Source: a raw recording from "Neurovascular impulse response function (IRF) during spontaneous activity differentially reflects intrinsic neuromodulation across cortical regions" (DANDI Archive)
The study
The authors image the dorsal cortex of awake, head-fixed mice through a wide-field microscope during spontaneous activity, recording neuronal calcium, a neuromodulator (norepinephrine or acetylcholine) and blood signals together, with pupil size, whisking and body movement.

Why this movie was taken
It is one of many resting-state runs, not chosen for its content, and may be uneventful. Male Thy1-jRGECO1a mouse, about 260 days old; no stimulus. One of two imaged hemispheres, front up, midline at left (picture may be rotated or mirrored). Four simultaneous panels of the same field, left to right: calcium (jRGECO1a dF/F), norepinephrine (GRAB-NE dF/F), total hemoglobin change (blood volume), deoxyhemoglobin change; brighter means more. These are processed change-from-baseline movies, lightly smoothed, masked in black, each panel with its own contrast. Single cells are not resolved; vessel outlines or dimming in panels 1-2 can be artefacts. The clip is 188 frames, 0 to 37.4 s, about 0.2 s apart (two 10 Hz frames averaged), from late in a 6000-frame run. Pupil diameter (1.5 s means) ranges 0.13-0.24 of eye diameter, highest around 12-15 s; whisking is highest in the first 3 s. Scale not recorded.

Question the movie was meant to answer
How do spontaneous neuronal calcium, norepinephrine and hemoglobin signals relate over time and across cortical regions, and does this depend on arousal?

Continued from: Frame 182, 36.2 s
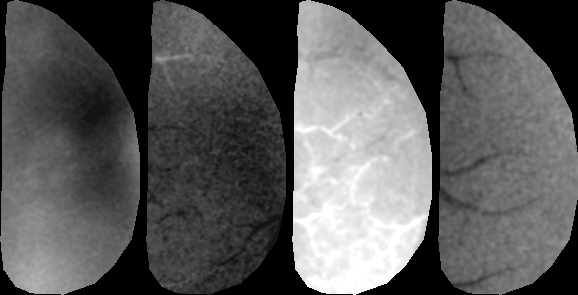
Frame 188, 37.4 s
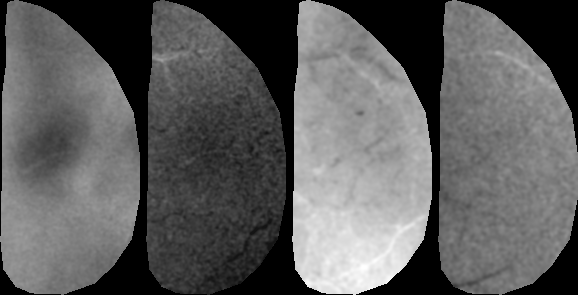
Hyperemia is ending, and it ends last in the posterior cortex, where neurons were recently most active. Central arteries lose their brightness by 36.8-37.0 s as total hemoglobin falls across the hemisphere, but posterior tissue and one posterior-lateral artery stay fuller to the end. A further posterior pyramidal burst at 36.4 s, together with a far-lateral one, may help sustain that dilation.

Deoxyhemoglobin climbs back after 36.6 s and the central veins fade, so washout is weakening; the most posterior vein stays dark, still carrying oxygenated blood. The lateral part of the frontal vein instead becomes deoxygenated by 37.2-37.4 s, plausibly because frontal-lateral neurons had been silent and drew little extra flow.

Frontal-lateral and central silence deepens at 36.8 s, then frontal-lateral neurons burst at 37.2 s while central-medial cortex is silent. The clip ends too soon to show the vascular answer. The nearby bright frontal branch precedes this burst.

GRAB-NE recovers by 37.0 s but slips again, so no sustained norepinephrine change is evident.

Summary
Pyramidal networks switched regional patterns within fractions of a second, whereas blood signals changed over seconds. Active cortex draws inflow, while norepinephrine can oppose it. Broad calcium bursts came at 8.0, 9.2, 28.6 (the strongest) and 31.2 s, with regional ones between, such as posterior cortex at 29.8 and 34.4 s; activity was more even around 12-14 s. GRAB-NE rose around the pupil maximum, surged at 14.6 s and remained high at 16.2 s. Blood volume fell nearly 6 uM below baseline, first in arteries and then in draining veins too, and deoxyhemoglobin rose as slower inflow probably let tissue extract more oxygen. Similar, smaller low-volume phases occurred around 4 and 23.6 s. Refilling and washout followed at 17-19 s and 25-27 s. Only after about 26.6 s did blood volume stay clearly above baseline, with GRAB-NE near its baseline, and local hyperemia ended last in posterior cortex.

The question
The movie answers partly. Locally, calcium leads blood volume: in all seven territories compared, departures from the hemisphere's average in calcium were followed by matching departures in total hemoglobin 0.8-1.2 s later (r 0.40-0.64), most visibly posteriorly (34.4 to 35.4-36.2 s). Across the whole hemisphere calcium predicted volume weakly (r 0.33), whereas GRAB-NE mirrored it (r -0.91) with almost no delay (0.2 s). Norepinephrine-driven constriction fits, but so short a lag, opposite vessel contrast and volume loss that sometimes began earlier also fit hemoglobin absorption. Local GRAB-NE patches followed calcium in the same frame (r 0.6), which could be fast covariation or jRGECO1a light in the sensor channel (3-9% in a similar microscope, PMC11177117), so regional norepinephrine maps are unsafe here. Arousal dependence is suggested only by the 12-15 s episode; at 23.6 s volume fell and GRAB-NE rose with the pupil below its median. Causation is unresolved.

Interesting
1. Lateral cortex repeatedly refilled first: far-lateral then frontal-lateral at 15.0-16.2 s, and both at 24-25 s. Stronger local coupling, recent local bursts or weaker norepinephrine constriction could explain it. The pattern is fairly clear, the mechanism uncertain. Measure arteriole diameter there and centrally with two-photon imaging, with and without adrenergic blockade.

2. One frontal vein carried unequal oxygenation: its lateral part was deoxygenated at 27.8-28.8 and 37.4 s, after frontal-lateral silence, while the medial part was not. Tributaries may report separate cortical territories. Moderately sure of the pattern; the cause is a guess. Map flow direction and venous oxygen while activating each territory.

3. The low-volume phases near 4, 15.5 and 23.6 s each followed slightly raised whisking (0-3, 10.5-15 and 19.5-22.5 s), with deoxyhemoglobin falling before volume did. Small movements may bring faster breathing and better-oxygenated blood (as in moving mice, PMC6893036), then noradrenergic constriction. Low confidence from three events with coarse behaviour traces. Record breathing, test whisking-aligned averages across the full run, then silence locus coeruleus while measuring vessel diameter, using a ligand-insensitive control sensor.

